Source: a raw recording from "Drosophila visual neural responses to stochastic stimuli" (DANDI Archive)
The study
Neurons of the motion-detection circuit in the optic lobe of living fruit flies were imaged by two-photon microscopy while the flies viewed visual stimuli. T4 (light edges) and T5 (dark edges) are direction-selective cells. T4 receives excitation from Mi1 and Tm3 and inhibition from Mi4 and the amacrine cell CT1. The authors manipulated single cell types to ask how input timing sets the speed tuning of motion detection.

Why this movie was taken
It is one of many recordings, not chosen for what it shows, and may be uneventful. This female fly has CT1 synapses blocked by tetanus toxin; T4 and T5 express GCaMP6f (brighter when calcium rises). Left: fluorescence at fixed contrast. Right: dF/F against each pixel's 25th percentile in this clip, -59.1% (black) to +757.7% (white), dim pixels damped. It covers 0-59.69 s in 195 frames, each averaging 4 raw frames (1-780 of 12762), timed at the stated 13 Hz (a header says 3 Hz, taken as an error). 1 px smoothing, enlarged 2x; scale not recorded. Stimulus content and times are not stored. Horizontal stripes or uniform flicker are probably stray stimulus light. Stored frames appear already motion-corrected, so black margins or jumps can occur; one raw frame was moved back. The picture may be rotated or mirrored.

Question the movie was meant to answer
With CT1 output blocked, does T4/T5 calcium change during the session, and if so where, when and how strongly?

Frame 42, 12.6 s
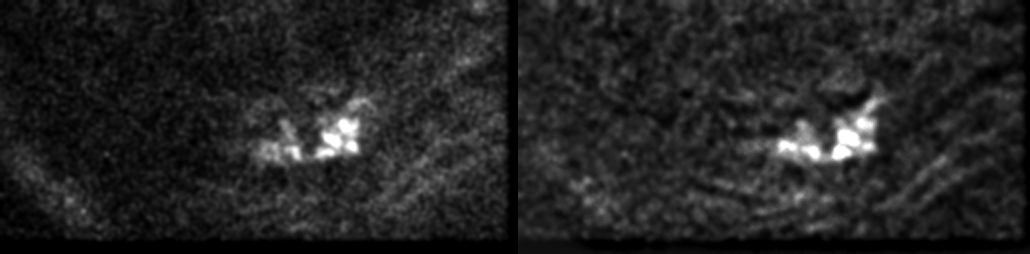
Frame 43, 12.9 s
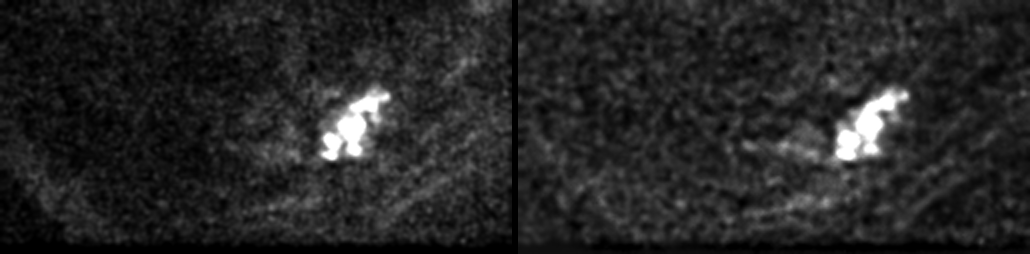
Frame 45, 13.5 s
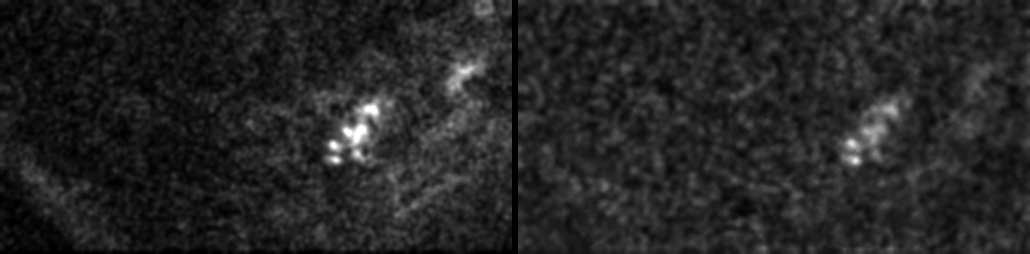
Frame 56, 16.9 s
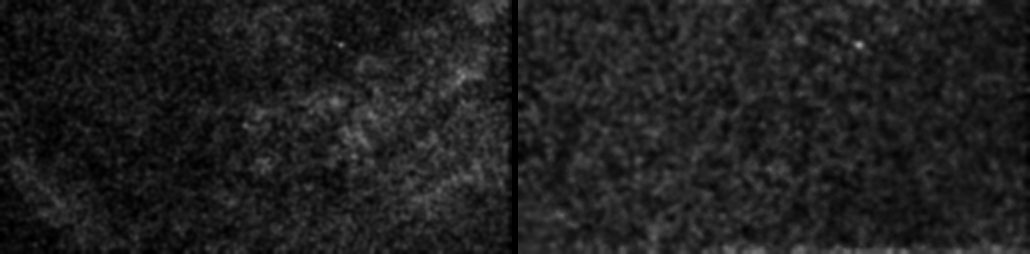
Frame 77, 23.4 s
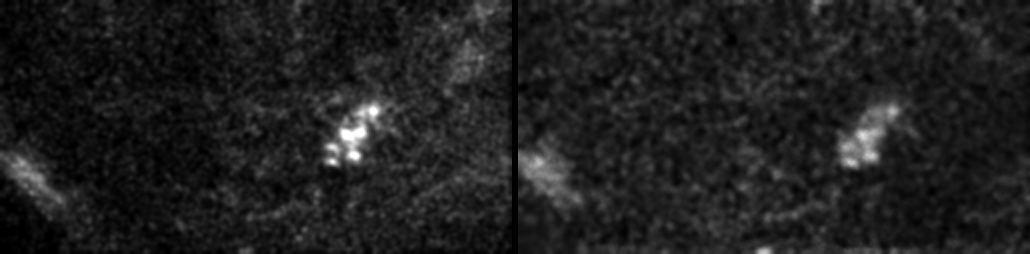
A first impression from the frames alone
The cluster is nearly silent when the sweep reverses, although both light and dark ramps drive it in the first pair. Frames: the cluster is very strong at 12.6-13.2 s and 23.4-24.6 s. At 34.5-35.4 s and 46.8-47.7 s, while the mid-field arbor is at or near the display ceiling, the cluster has little or no dF/F, although the plane appears similar. The arbor shows the reverse preference. The cluster responds again at 40.0-40.9 s, so it had not simply bleached or been lost from view. Inference: this is a local opponent pair, and null-direction suppression may survive in some cells despite CT1 block, through Mi4 in T4 and other inputs in T5. One cycle per direction is too little to establish selectivity.

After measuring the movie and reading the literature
One fly cell patch prefers one sweep direction
In one fly whose CT1 cells carry a synapse-blocking toxin, a small patch of motion-sensing nerve endings lit up strongly when a light and then a dark edge apparently crossed the screen one way and much less on the return, while a neighbouring patch did the opposite; but the first patch also fired twice when no edge seemed to be moving, so its preference is suggestive, not proven.

What is missing comes first. The stimulus log, later cycles and unclipped data were unavailable, so repeatability could not be tested, and neither could toxin efficacy. The two other CT1-blocked flies had no site usable for the comparison (0 of 16 and 0 of 5). Everything below about CT1 block concerns one fly.

The observation holds in the pixels. The varicosity cluster brightens strongly in 2 of 2 forward ramps (dF/F at least 6.7 and 5.2) and weakly in 2 of 2 reverse ramps (0.99 and 0.25); the mid-field arbor does the opposite (0.45, 0.68, then 5.7 and 4.1). A cluster mask drawn only from an unrelated bout, and arbor masks drawn from one ramp and tested on the other polarity, give the same picture. Processing is an unlikely cause: intensities were linearised, clipping shrinks the contrast, four-frame averaging cannot reverse a preference, and the cluster brightens again later. The excerpt does matter: one minute holds one cycle, so a coincidence of bouts can imitate selectivity. Slight defocus in the reverse dark ramp is not excluded (structure match 0.81).

T4 and T5 terminals lie in layers of opposite preference (PMC5582866). A no-driver control shows this: two adjoining strips with mirrored waves, crossing times summing to 46.8 s, and dark following light by about 12.3 s. If the script is shared, the returning light edge should cross the cluster at 33.9 s, when it gave its weak answer. The arbor's responses are 12.3 s apart. In the main fly 4 of 14 sites share one preference for light and dark, with no conflicts, 2 without clear preference and 8 answering one polarity.

The evidence against the cluster is substantial. Two of its four large episodes, at 40 and 43 s, occur in steady glow; the first dark bout starts early; and a circular-shift test gives p=0.06 for it alone, against 0.02 for the arbor. The reader's use of the 40 s bout to show the cell was visible is fair, but that bout does not look visual.

The proposed cause, suppression surviving through Mi4 or other inputs, is untested. Failure of preferred-direction enhancement would look the same. PMC13211874 discusses such redundancy.

Light, dark and 40 s events light nearly the same varicosities (r=0.87-0.93). One cell answering both polarities is possible, but irregular firing or interleaved terminals fit too.

The source paper could not be opened. The result is a real and largely expected opponent pair in one fly; selectivity of the cluster remains unproven, and the remaining raw cycles could decide it.

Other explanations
1) The cluster is an irregularly active cell whose bouts happened to fall in the first pair. For: 2 of 4 large episodes lack a ramp; the 40 s bout lights the same varicosities (r=0.87-0.93 with unclipped-frame sweep patterns); early dark bout; p=0.06. Against: the 12.9 s event ends a continuous wave through the neighbouring arbor. 0.25 for the cluster; the arbor is unaffected.

2) Defocus or motion hid the cluster on the return. For: structure match 0.81 in the reverse dark ramp. Against: 0.91 in the reverse light ramp, small shifts, strong response at 40 s. 0.05.

3) Adaptation, bleaching or display scaling. Against: dF/F up to 3.87 later; linearised left-panel values, with clipping only shrinking the difference. 0.02.

4) The second pair is not the reverse of the first at this site. For: stimulus not stored. Against: mirrored control times, reversed wave here, weak response at the predicted time. 0.05.

5) Toxin ineffective in this fly: selectivity stays real but says nothing about CT1. Untestable here.

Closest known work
Nearest opened: PMC5582866 (passages read). Same: each lobula-plate layer has one preferred direction, with selectivity about 0.8 for ON and for OFF edges. Differs: CT1 not blocked; flies averaged. What is left as new: only that one opponent pair appears in one CT1-toxin fly, for one cycle.

PMC13211874 (passages read): suggests degenerate null suppression involving Mi4, C3 and CT1, and uses moving ON/OFF edges to find T4/T5 terminals; it blocks C2/C3, not CT1. 

PMC7069908 (passages read): review placing Mi4, C3 and CT1 on the T4 null side and CT1 on the T5 null side; no CT1 toxin result in the passages read. 

PMC8371135 (passages read): Tm9, Tm2 and CT1 give T5 ON information; no CT1-block result in the passages read. 

PMC5047565 (not opened, abstract opening only): T4/T5 terminals in four directional regions. PMC9474608: not readable.

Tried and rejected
More activity outside the sweeps in CT1-blocked flies: a first measure separated all three from the controls (0.84, 0.83, 0.70 against 0.09, 0.43, 0.55), but after excluding moved frames and subtracting the quiet level the groups overlapped (0.59, 0.85, 0.24 against 0.03, 0.33, 0.52). A site count again differed (4 of 14, 8 of 16, 0 of 5 sites against 0 of 17, 1 of 12, 0 of 15), but it does not exclude movement, one blocked fly shows none, and the fly is the unit. Kept only as an untested lead.

Plane fits to the waves were poor in the main movie (R2 0.09-0.60), so wave order was judged from neighbouring sites and the control. The pixelwise light/dark correlation was negative in the two other CT1-blocked flies (-0.71, -0.78), from 148 and 31 pixels, too few to interpret. The 40 s bout was not accepted as visual.

